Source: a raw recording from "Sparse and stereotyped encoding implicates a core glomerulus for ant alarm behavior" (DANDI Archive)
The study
The authors image the antennal lobe, the brain's first smell centre, in living clonal raider ants (Ooceraea biroi) given alarm pheromones, general odorants or paraffin oil (negative control). They ask how alarm pheromones are represented across glomeruli and how alike this is between individuals.

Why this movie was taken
It is one of many recordings across ants and odours, not chosen for its content. A worker 97-104 days into adulthood received 48% 6-methyl-5-hepten-2-one, an ant alarm pheromone, from 2.3 to 7.3 s. Olfactory sensory neurons express GCaMP6s, which brightens as calcium rises. The right lobe is shown; up is lateral, right is anterior, though the picture may be rotated or mirrored. Left panel: fluorescence, dim planes brightened. Right panel: largest dF/F among the planes relative to the first two volumes, black (0% or less) to white (+150%); falls are not shown. Both project 8 of 33 planes, 15 µm apart, at 35-140 µm depth, so depth is lost and some glomeruli may be missed. 40 volumes, about 1.2 s apart, 0 to 47.18 s; 0.385 µm per pixel. Sideways shifts were corrected, bleaching was not; movement or depth drift can cause speckle, patches or bright edges at right.

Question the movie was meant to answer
Does calcium in the lobe change around this odour, and if so where, when and for how long?

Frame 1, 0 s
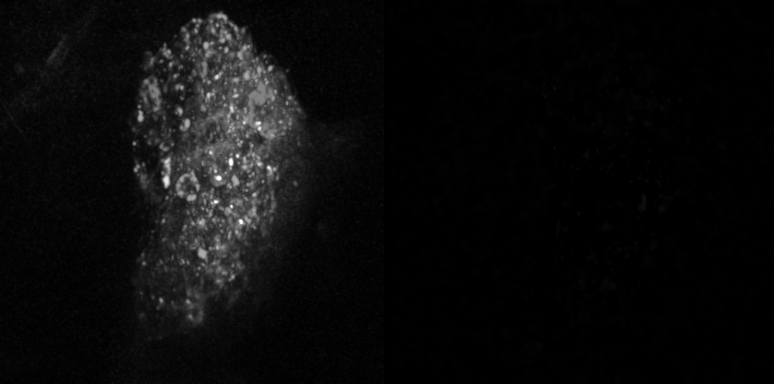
The antennal lobe is at rest, about two seconds before the alarm pheromone arrives. Olfactory sensory neurons in the antenna send their axons here. In insects generally, axons from neurons sharing a receptor converge on one glomerulus, where they contact projection neurons, which carry the signal to higher brain centres, and local interneurons. Clonal raider ants have roughly 500 glomeruli, so an odour can be encoded by which ones become active. When odour opens receptor channels, spikes reach the axon terminals and calcium enters to trigger transmitter release. Because only the sensory neurons carry GCaMP6s, the movie reports this input to the lobe, not the output of its target cells.

Sensory axons fill the elongated lobe, outlining some rounded or ring-like glomeruli among many bright puncta. The puncta could be swollen terminals or indicator aggregates; their brightness mixes indicator abundance with resting calcium, so it is not evidence of activity. The dF/F map is almost black, with only faint scattered flecks that do not form a glomerulus. That is expected, since this volume helps define the baseline, so it cannot exclude steady firing. The test is whether the pheromone recruits few glomeruli or many, and how long their calcium stays raised.

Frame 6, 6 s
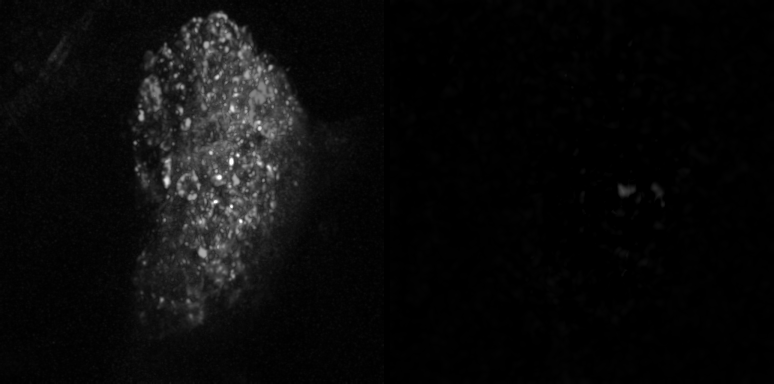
A small group of sensory terminals is loading with calcium while most of the lobe stays near baseline, but it is not clear that the alarm pheromone drives them. Fluorescence begins to rise at one site as the odour valve opens at 2.3 s, strengthens into a patch about 4 µm across by 4 to 5 s, and is joined by a clear second patch by 6 s. Both lie midway along the lobe, toward its anterior side, and their gains remain well below +150%.

Each patch may be part of one glomerulus, fed by neurons whose receptors bind this ketone. Two things argue for caution. A second trial of this ketone in the same ant brightened neither site, and in trials with other alarm pheromones clear responses first appear at about 6 to 8 s, so the odour probably needs several seconds to reach the antenna. Spontaneous firing therefore fits the early sites as well as odour does. Weaker flecks elsewhere come and go and are not convincing responses. Tissue movement is a less likely source of the main patch, which recurs at the same site with a matching rise in raw fluorescence while the surrounding puncta stay in place.

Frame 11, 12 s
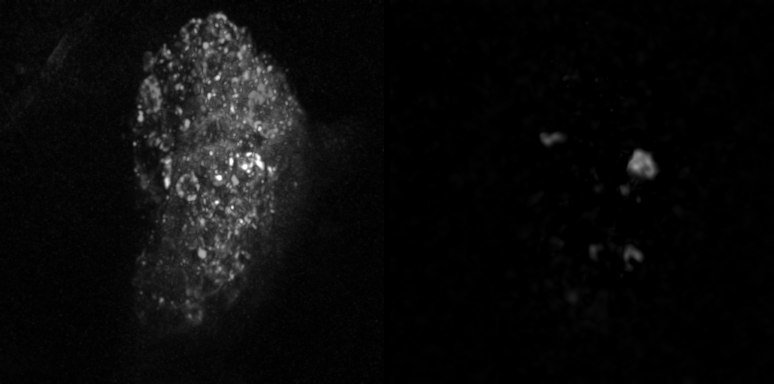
The lobe's sensory input grows and changes membership around the end of the odour pulse at 7.3 s. The two early sites weaken: the more anterior one is gone by 10 s, and the first holds until about 11 s, then starts to shrink. Meanwhile, terminals just lateral to the first site begin loading with calcium: their raw fluorescence lifts at about 7 s, the dF/F rise is clear by 8 s, and it climbs to about +55% by 12 s, the strongest response yet. The rising terminals partly outline a glomerulus about 10 µm across while neighbouring landmarks stay put, which favours calcium entry over movement. A weaker site farther medial builds from 8 to 11 s and then holds; another near the posterior edge flickers, then strengthens by 12 s, when a small spot also appears just posterior to the medial site. The response is still sparse, but broader than the two early sites suggested.

GCaMP6s lag alone cannot easily explain a climb lasting almost five seconds after the valve closes. In this ant, a different alarm pheromone also first evoked a response at about 6 to 7 s, so slow odour delivery probably explains much of the late start. Lingering ketone with slowly responding neurons, an offset response, or release from presynaptic inhibition could add to the climb; this movie cannot separate them.

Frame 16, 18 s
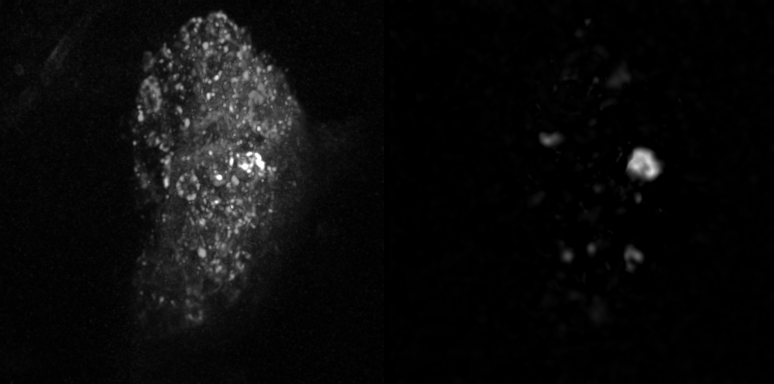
The strongest responding terminals reach a still higher calcium level more than 10 s after the pheromone valve closed. Their dF/F almost pauses near +60% from 12 to 16 s, then steps up to about +95% by 18 s, and raw fluorescence rises at the same place. The rise is strongest around a dimmer centre, suggesting terminals concentrated in a glomerulus's outer shell, as sensory axons are in honeybees [PMC4148592], although projection could produce a similar ring.

The rest of the lobe does not follow: the medial and posterior-edge sites hold roughly level, and the first early site fades into flicker. A small site posterior to the medial one appears by 16 s and persists, while a diffuse lateral patch emerges. Fine flecks and streaks also increase by 18 s, so slight tissue drift may contribute to the patch and to part of the second step.

So long a climb argues against indicator lag or a brief offset burst, and favours continuing drive, perhaps from lingering ketone. In a second trial of this ketone in the same ant, the same glomerulus climbed over a similar time, so spontaneous activity is unlikely to explain it.

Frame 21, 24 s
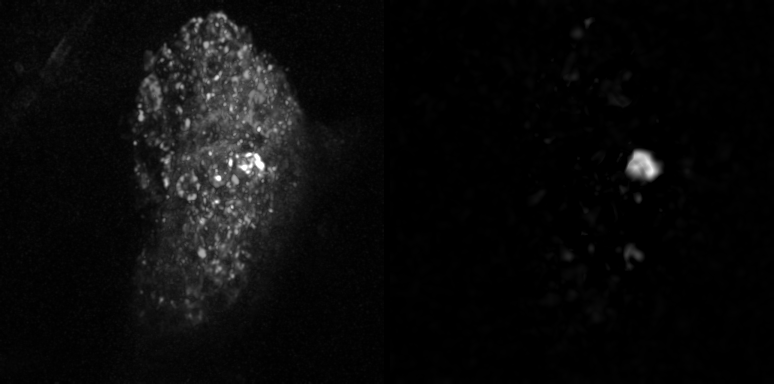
The strongest glomerulus stops gaining calcium and holds a plateau, while weaker sites lose theirs. Its dF/F stays near +90 to +100% from 18 to 24 s, apart from a short dip near 22 s, and its dim centre partly fills in. Calcium entry and removal are probably close to balance there. GCaMP6s usually decays within seconds of firing stopping, so a plateau lasting to almost 17 s after the valve closed suggests these terminals are still being driven. In flies, calcium in sensory terminals likewise stays high under continuing odour, even though firing adapts [PMC6581506]. Indicator saturation could also flatten the top.

The posterior-edge site fades steadily and is almost gone by 24 s. The main medial site dims by about a third, and the smaller sites posterior to it lose half or more. If ketone lingers at a falling concentration, neurons with the most sensitive receptors would hold out longest; differing adaptation would look similar. Uncorrected bleaching adds to the decline, but the rest of the lobe dims by only about 3% here, far too little to erase the posterior site.

The diffuse lateral patch spreads at 19 s, then breaks up by 21 s, so it remains a doubtful response.

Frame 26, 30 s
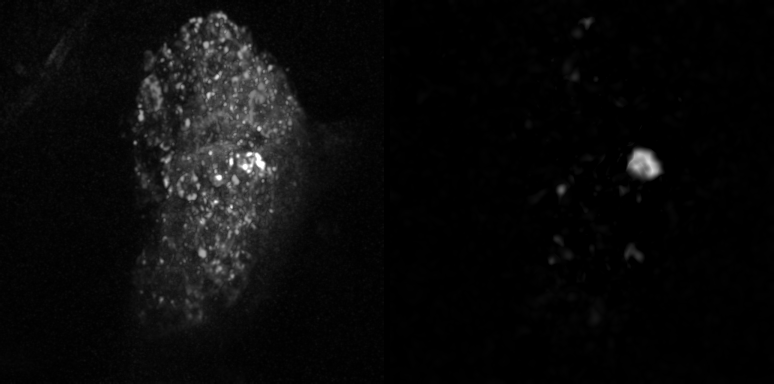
The strongest glomerulus keeps its plateau, with no measurable release. Its dF/F fluctuates between about +87 and +94% from 25 to 30 s, and the slightly lower values at 29 to 30 s lie within that scatter, although the dim centre shows again. Raw fluorescence at the same place stays high, almost 23 s after the pheromone valve closed. Had firing ended during the plateau, GCaMP6s should have fallen much further, so these terminals are probably still driven, perhaps by ketone lingering at the antenna. Slow calcium clearance could contribute. The main medial site dims gradually, and bleaching could account for part of that.

Small spots emerge posterior to the main medial site at 28 s, and another appears abruptly posterior to the strongest glomerulus at 29 s; none grows further by 30 s. They are smaller than the main response and arrive very late, so spontaneous activity or slight depth drift across puncta is more likely than fresh odour recruitment. The sustained input thus remains concentrated in one glomerulus or a tight cluster.

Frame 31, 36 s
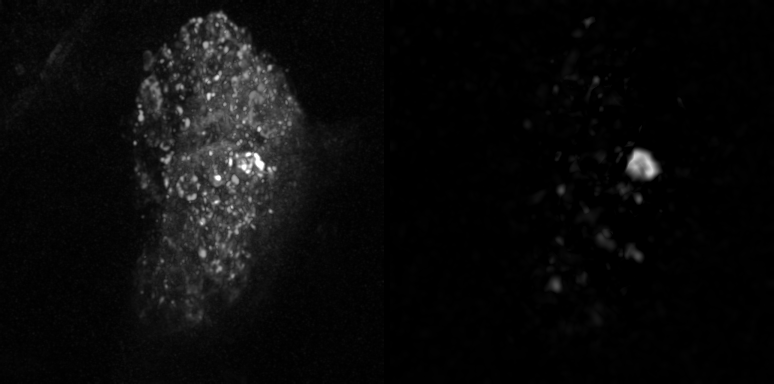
The strongest glomerulus keeps its calcium high almost 29 s after the pheromone valve closed. Its dF/F stays level at about +90 to +95% from 30 to 36 s, and the brighter shell around a dimmer centre persists. Continued firing in these sensory neurons, perhaps driven by ketone still leaving the antenna, remains the likeliest explanation, though slow calcium clearance or a lasting baseline shift could contribute. The main medial site also holds roughly level.

Elsewhere, weak signals accumulate. A spot just medial to the strongest glomerulus strengthens by 31 s and persists; another in the posterior-medial lobe appears faintly at 33 s and is clear by 34 s; a diffuse patch posterior to the main medial site follows at 35 s. The first early site, quiet since about 17 s, also begins to brighten again at 35 to 36 s. Late or spontaneous terminal activity is possible, but fine flecks increase across the lobe too, so slight depth drift is probably the better explanation. Convincing sustained input remains sparse.

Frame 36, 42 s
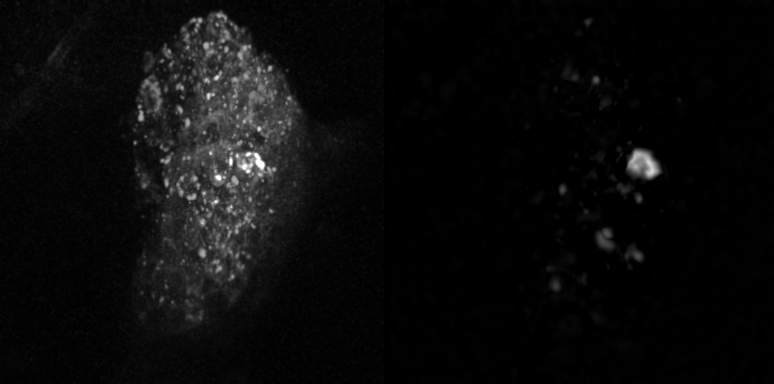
The strongest glomerulus still holds its calcium high, almost 35 s after the pheromone valve closed, with no net fall in dF/F from 36 to 42 s. Many fine flecks across the lobe vanish together at 38 s, along with the spot just medial to this glomerulus, then partly return by 41 to 42 s. Such shared coming and going fits small tissue movements better than separate terminals firing in step. The main response dips by about a sixth at the same moment and recovers by 40 s, so movement affects its size a little but cannot create it. The case for a real, lasting calcium rise is stronger, although its cause remains open: continued drive, slow clearance or a shifted baseline.

The patch posterior to the main medial site does not vanish with the flecks. It becomes more compact and nearly doubles in dF/F, so the drift explanation given at 36 s is weaker there, although projected raw fluorescence does not clearly rise at that place. The first early site also stays bright while the flecks are gone, so its neurons may be active again. The main medial site broadens briefly at 38 to 39 s, then shrinks back, while the posterior-medial spot gradually dims.

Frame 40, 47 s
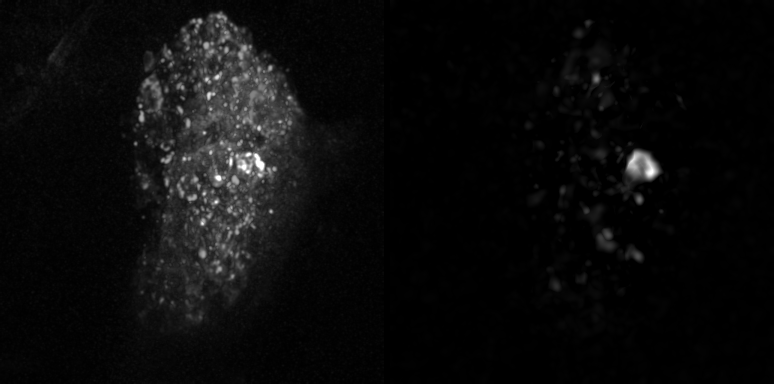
The strongest glomerulus still holds its calcium high when the recording ends, almost 40 s after the pheromone valve closed. Its dF/F does not fall from 42 to 47 s, and its anteromedial rim even brightens at the end, locally reaching +150%. Slow clearance alone should have produced a decline by now; continued drive or a shifted baseline fits better. The late brightening may be partly movement, because fine flecks increase across the lobe from 44 to 45 s.

The first early site, just medial to this glomerulus, strengthens at 44 s to about its original level, then fades by 47 s, while a small spot beyond it persists. Such a return so long after the odour suggests fluctuating spontaneous activity or drift there. The main medial site and the patch posterior to it remain, the latter slightly weaker by 47 s.

Sensory input was therefore sparse, and lasted mainly in one glomerulus or tight cluster. Although that response began only as the valve closed, a second trial of this ketone in the same ant gave the same late start, slow climb and long plateau at the same glomerulus, so it is very probably evoked by the odour delivery. An oil control is still needed to tie it to the ketone itself.

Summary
In the antennal lobe, olfactory sensory axons deliver odour signals to glomeruli; GCaMP6s reports calcium in those axons, not the lobe's output. At 0 s the dF/F map is almost black. A small site midway along the lobe, toward its anterior side, brightens by 4 to 5 s, and a second joins it by 6 s. The second is gone by 10 s; the first fades between 12 and 17 s, then brightens again between 35 and 45 s. Terminals just lateral to the first site start loading with calcium at 7 to 8 s, reach about +55% by 12 s and +95% by 18 s, and stay near +90% to the end at 47 s. Weaker medial and posterior-edge sites appear between 8 and 12 s; the posterior-edge site is almost gone by 24 s, whereas the main medial site persists. Later small signals partly come and go with flecks across the lobe, so many probably reflect movement. Sensory input is therefore sparse, and sustained mainly in one glomerulus or tight cluster.

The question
Largely answered. Calcium very probably changes around this odour. The strongest rise, in a glomerulus about 10 µm across midway along the lobe on its anterior side, begins at 7 to 8 s, as the valve closes, is clear at 12 s, full by 18 s and still high at 36 and 47 s, with matching raw fluorescence. It lasts at least 39 s, and its end is not seen. A second trial of this ketone in the same ant gave the same late start, slow climb and long plateau there, so chance is an unlikely cause. The main medial site rose again in that trial, more weakly; the two early sites and the posterior-edge site did not, so their link to the odour is doubtful. Most of the lobe shows no convincing increase, but decreases are hidden in the map and some glomeruli may be missed. Without an oil trial, the movie cannot prove that the ketone itself is the cause.

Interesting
1. The strongest input outlasts the five-second pulse by almost 40 s. Lingering ketone, persistent receptor-neuron firing or a baseline shift could explain it. Another alarm pheromone, 4-methyl-3-hexanol, drove a different site hardest in this ant, and that response had largely faded by 47 s, so such persistence is not shared by every odour and site. I am confident of the rise, not of its cause. Measuring ketone at the antenna with a photoionisation detector, recording from the sensory neurons and running oil trials would test this.

2. Calcium in that glomerulus is highest around a dimmer centre, visible at 12 s and clear at 36 and 47 s, and a ring appears again in the second trial. Sensory terminals may crowd its outer shell, as in honeybees [PMC4148592], or several neighbouring glomeruli may overlap in projection. I am fairly confident of the pattern. Single planes and anatomical staining of the same lobe would decide.

3. The strongest response starts about five seconds after the valve opens, and responses to other alarm pheromones also start at about 6 to 8 s. The odour probably reaches the antenna late, so this need not be an offset response, and the sites that rise at 2 to 5 s may have fired before it arrived. I am moderately confident. Timing the odour at the antenna and repeating oil trials would test it.

